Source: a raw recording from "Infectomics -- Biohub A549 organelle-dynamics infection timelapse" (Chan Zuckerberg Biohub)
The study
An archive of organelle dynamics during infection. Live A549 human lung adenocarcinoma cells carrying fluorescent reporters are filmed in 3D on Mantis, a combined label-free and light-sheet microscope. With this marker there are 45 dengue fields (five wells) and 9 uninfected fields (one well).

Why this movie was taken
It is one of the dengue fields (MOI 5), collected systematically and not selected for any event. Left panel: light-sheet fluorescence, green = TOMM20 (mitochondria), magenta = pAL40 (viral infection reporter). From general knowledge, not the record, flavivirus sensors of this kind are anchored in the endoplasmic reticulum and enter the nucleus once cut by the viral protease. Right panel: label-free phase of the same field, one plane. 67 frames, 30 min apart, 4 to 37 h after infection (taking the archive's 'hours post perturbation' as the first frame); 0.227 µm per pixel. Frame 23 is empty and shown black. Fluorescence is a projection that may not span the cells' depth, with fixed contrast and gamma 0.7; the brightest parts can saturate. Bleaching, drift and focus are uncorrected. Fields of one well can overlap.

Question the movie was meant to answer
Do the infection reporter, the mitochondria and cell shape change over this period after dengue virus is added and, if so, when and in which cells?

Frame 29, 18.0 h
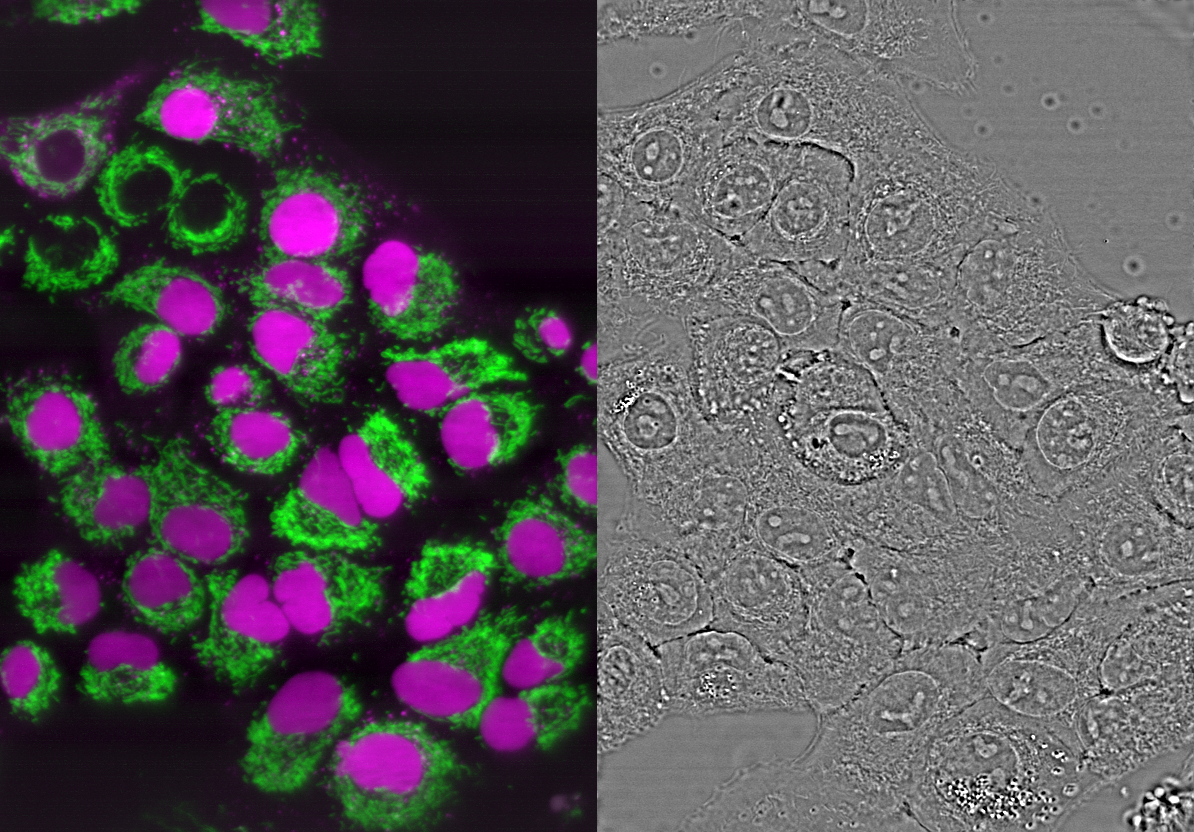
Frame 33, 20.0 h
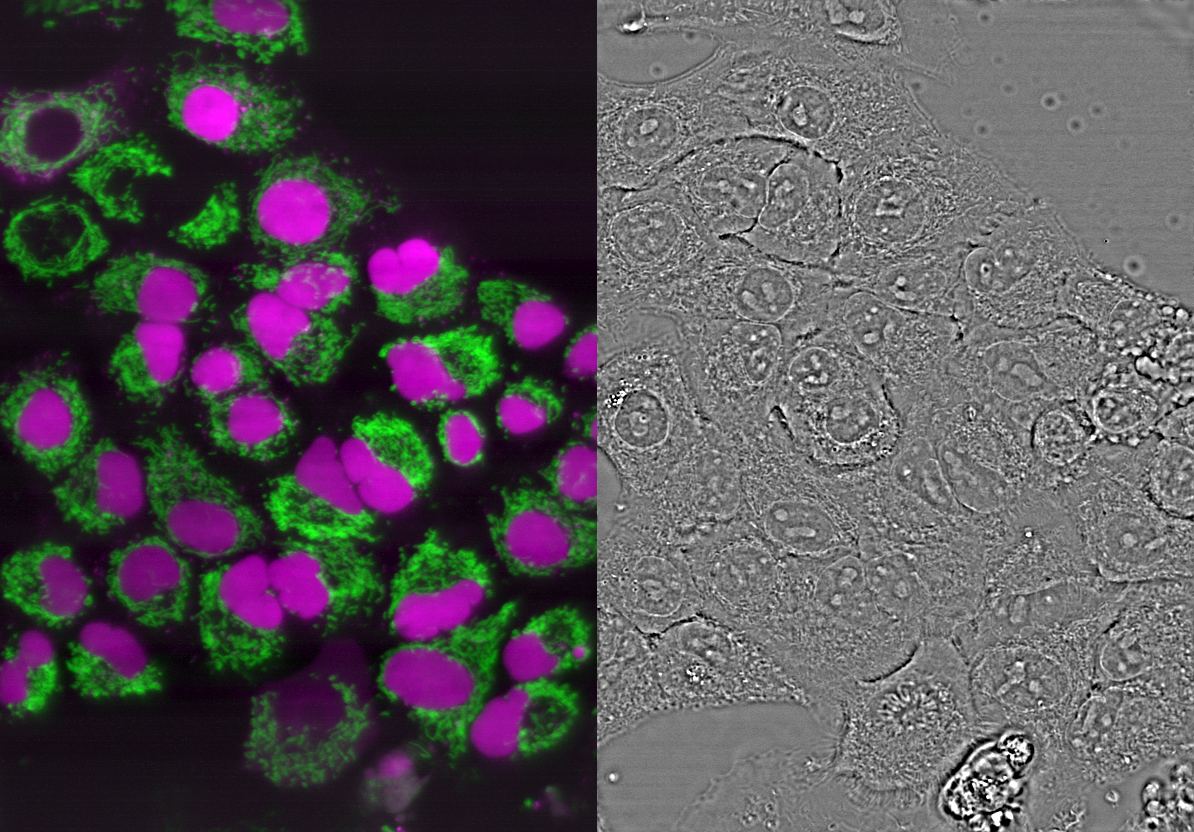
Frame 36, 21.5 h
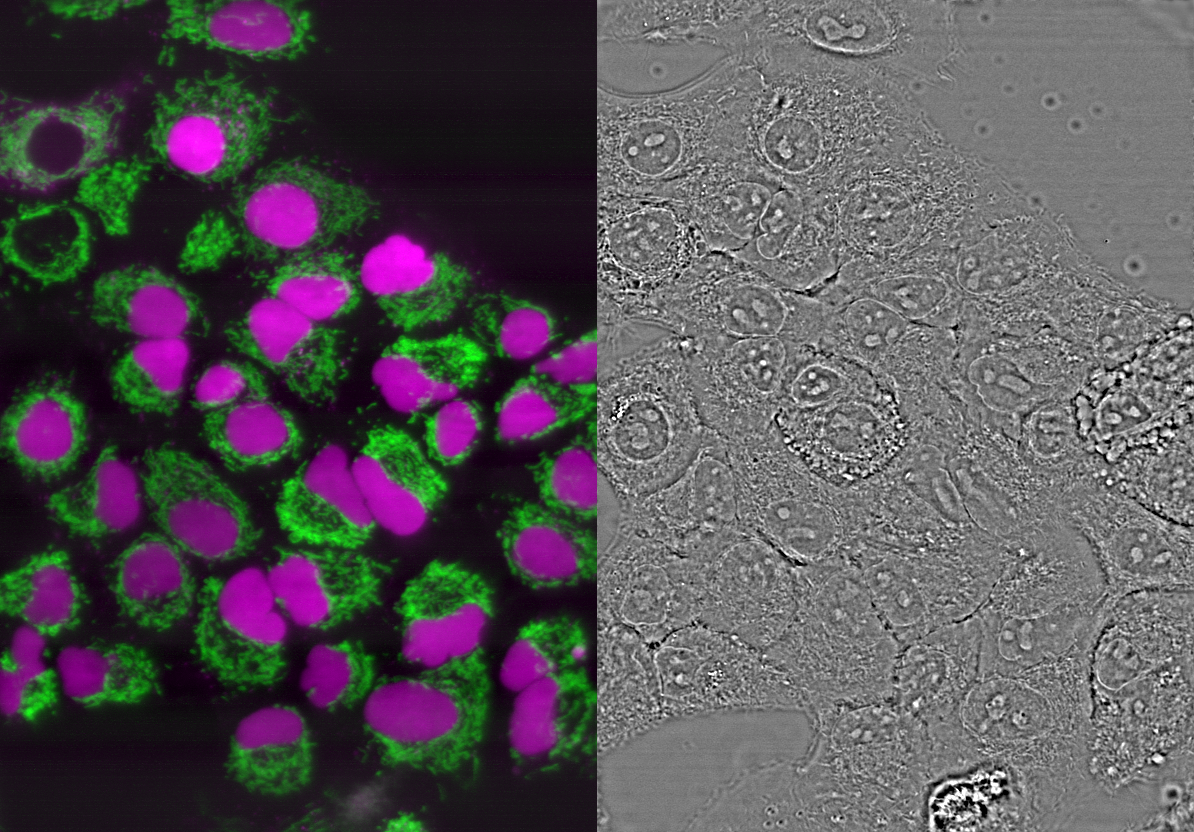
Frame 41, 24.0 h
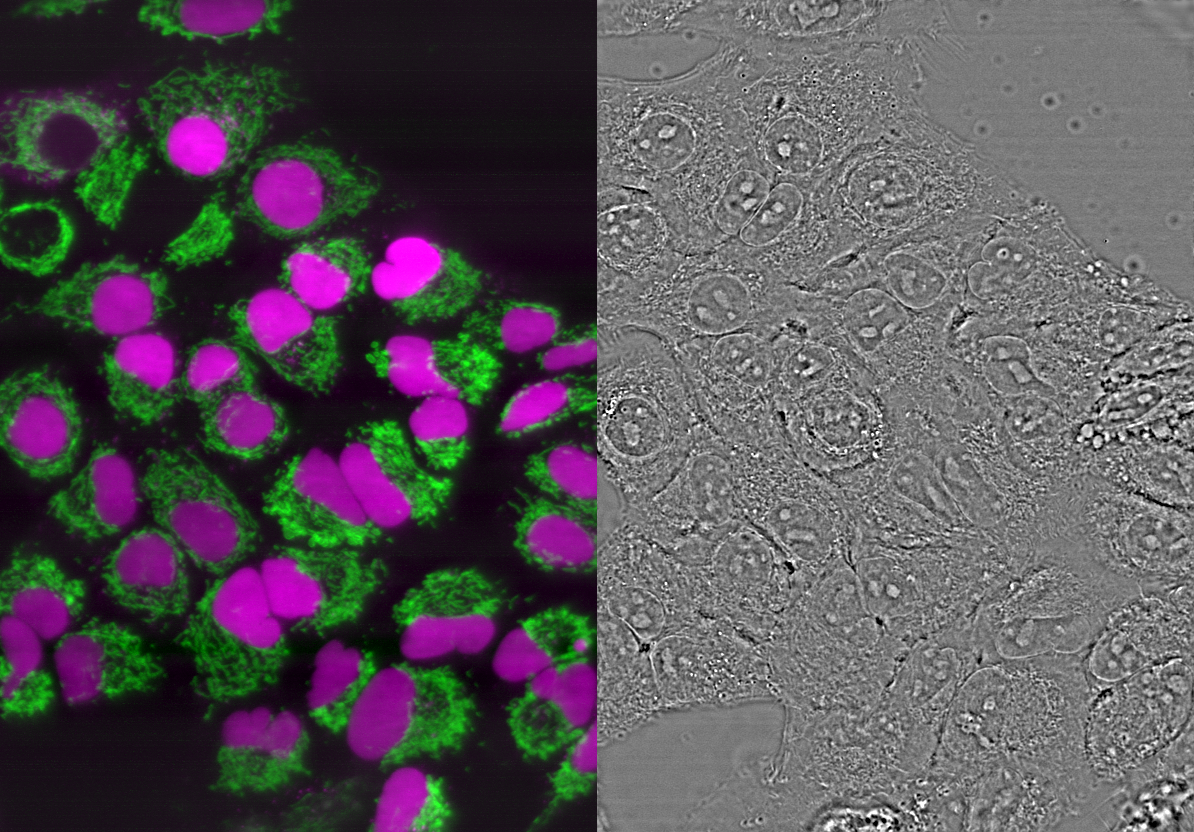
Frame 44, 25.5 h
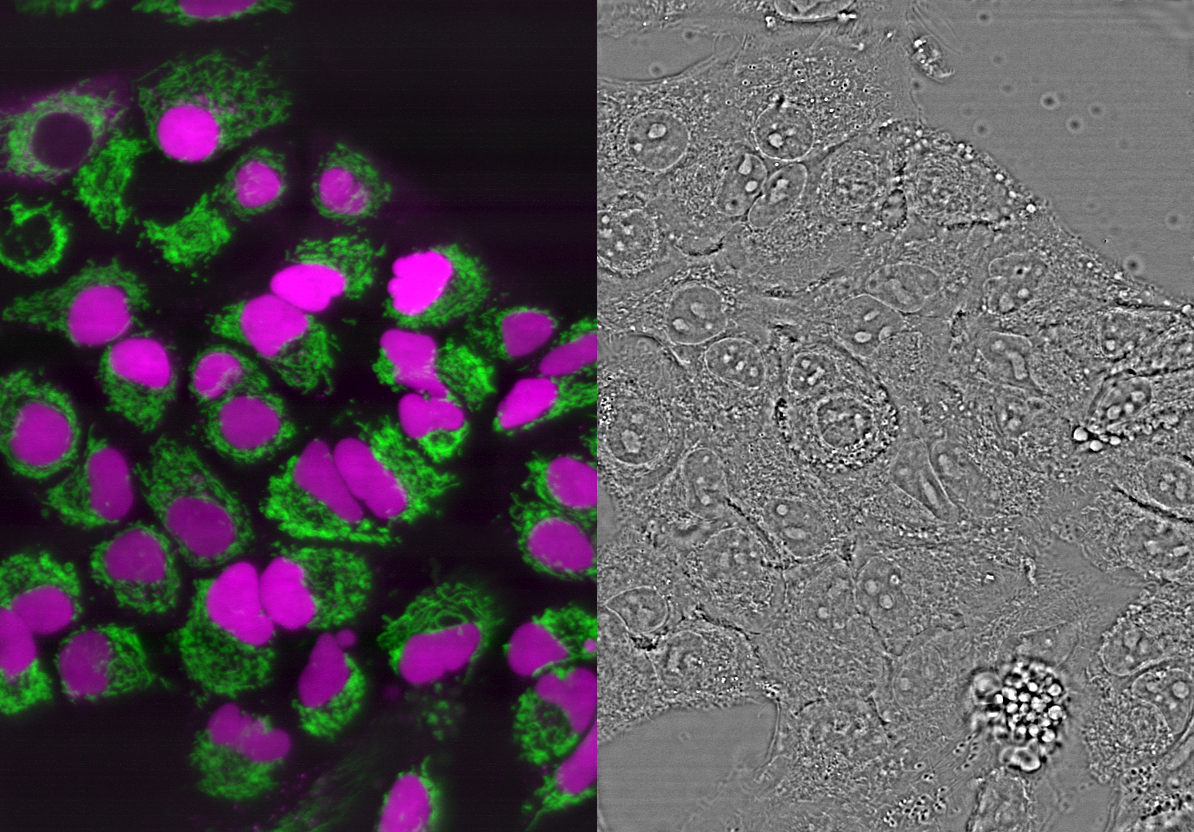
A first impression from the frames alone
The daughter inside the central pair keeps a conspicuously small nucleus for about 19 h. Seen: of the two daughters born near 17.5 h, the one that settles against the neighbour keeps a small round nucleus to 37 h, while its sister's enlarges. The pair shares one rounded outline, a crescent gap appears near 33 h, and the neighbour's nucleus is deformed and then smaller. Inference: confinement within or beneath the neighbour could limit spreading and nuclear growth, as in a cell-in-cell state without digestion. Unequal chromosome segregation could also make one small nucleus. This adds a nuclear-growth clue to the entosis question already raised.

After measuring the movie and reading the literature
One newborn cell's nucleus looks persistently small
After one cell divided, one daughter, lodged tightly against a neighbour, kept a nucleus that covered about 60% of its sister's area for 19 hours, but its outline jumps by half in 30 minutes, so the size partly reflects shape, and blocked growth was not shown.

The decisive tests, 3D nuclear volume, DNA content and a membrane label, cannot be run on these movies. What follows concerns one division.

A cell near the centre of the island divides at frames 27-28. Daughter B lands free; daughter A settles against neighbour C. The first reader's main fact holds: A's nucleus covers less area than B's in 39 of 39 frames at five thresholds, median ratio 0.55-0.62. Of 11 sister pairs in five dengue movies, none of the eight in other movies was as unequal (0.73-1.0); one edge pair in this movie came close (0.56, 0.80, 0.63), so A is extreme but not unique.

The growth inference is weaker. The difference exists in the first frame, 48 v 80 µm², before confinement could act for long. A's outline then goes from 52 to 79 µm² in 30 minutes, in fluorescence and in phase, and drops from 72 to 43 when the pair contracts. That is shape change, not growth. A taller nucleus could hold its sister's volume (arithmetic, not measurement). Against a pure shape account, A never reaches 80% of B, so a truly smaller nucleus, for example from unequal segregation, stays a strong rival (about 35% against about 50%). A and C follow each other only in level, not in frame-to-frame change.

Is A inside C? At frames 29-30 A is polygonal with a straight border to C, and its mitochondria fan out beside C until frame 57. Later a dark crescent opens (frames 58-60), and A then looks like a round body set into C's outline. But bright-rimmed voids around single nuclei also appear late in other dengue wells, once with a temporarily shrinking nucleus. One phase plane cannot separate embedding from overlap. Engulfment from birth is unlikely (about 10%).

The projection could contribute. It flattens height into area and may miss the top of rounded cells, and by frames 60-67 dim nuclei tend to measure small (rho 0.43-0.57), so late values of A and C may be too low. No such relation exists at frames 33 and 48, when A is already small. Display averaging or spliced frames do not explain it, since phase shows the same outlines.

The nearest opened paper, PMC5505699, establishes mitotic entosis; PMC10850064 shows that nuclear volume follows spreading. What remains new is a possible single instance in dengue-treated A549 cells. No dependence on virus was tested. The record is silent. The archive's z stack and membrane prediction could decide.

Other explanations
1. Unequal chromosome segregation, or a truly smaller daughter: about 35%. For: A/B is 0.60 at the first frame; mean brightness is equal (0.63 v 0.62), so projected total signal is 30 v 49; never reaches 0.8. Against: the reporter is not DNA and the projection type is unknown; no lagging chromosome or micronucleus seen at 30-min sampling.

2. Complete cell-in-cell (mitotic entosis) from birth that limits nuclear growth, as proposed: about 10%. For: timing right after mitosis; late round-in-round picture. Against: straight border, spread mitochondria, jump to 79 µm², no lasting vacuole.

3. The crescent is a shrinkage space or vacuolation late in infection. This concerns the gap only and is compatible with the readings above. Bright-rimmed voids form around single nuclei in at least 2 of 4 other dengue movies (3 cells zoomed, frames 55-64). One of these nuclei also fell from about 100 to 57-80 µm² and then recovered to about 100.

4. Measurement artefact as the whole cause: about 5%. It does contribute late: by frames 60 and 67 dim nuclei tend to be small (rho 0.43 and 0.57), whereas there is no such relation at frames 33 and 48 (rho 0.14 and 0.22, both not significant).

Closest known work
Nearest: PMC5505699 (opened in parts), Mitosis can drive cell cannibalism through entosis. Same: a daughter enters an adherent neighbour during or just after mitosis; one daughter may enter while the other does not; constitutive in MCF7 and HCT116. Differs: Cdc42/Rap1 perturbation, internalisation shown by confocal and electron microscopy, inner cell usually dies. Left as new: only a possible instance in dengue-treated A549 cells with a small viable daughter nucleus, and internalisation is unproven here.

PMC10850064 (opened in parts): live nuclear volume in RPE1; nuclear volume rises on spreading and falls on detachment. It makes small nuclei in poorly spread cells ordinary. Differs: single cells, true volume.

PMC8534218 (opened in parts): classification of cell-in-cell structures; prolonged mitosis can start entosis; inner cells can live 12 h or more, escape or divide; mentions EBV 'in-cell infection'. Its reference list includes Liang 2021, p53-dependent elimination of aneuploid mitotic offspring by entosis (title only; not found by), which would link rivals 1 and 2.

PMC10907354 and PMC7563411 (abstracts only): crescent host nucleus and large vacuole mark entosis; here the host nucleus is flattened only briefly and the gap lasts about 1.5 h.

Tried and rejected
Automatic sister-pair detection gave 22 candidates; viewing removed watershed splits, track breaks and wrong pairings and left 11 usable pairs, including this one. Digestion as the cause of A's reporter fall (0.59 to 0.29): rejected, since C falls as much (0.43 to 0.22) and B (0.67 to 0.45) and the field median (0.49 to 0.33, frames 40-67) fall too. Mitochondria over A's nucleus as proof that C covers it: rejected, the same overlay occurs on other daughters. Threshold or focus artefact as the source of the 52-to-79 jump: rejected by the threshold sweep and the phase outline. 'Smallest nucleus of the field' as strong evidence: dropped, margin within error. Two uninfected zooms showed ordinary side-by-side cells. Searches for cell-in-cell in flavivirus infection or A549 gave no direct report; weak evidence of absence. A check returned no output and was rerun as 41 and 42.

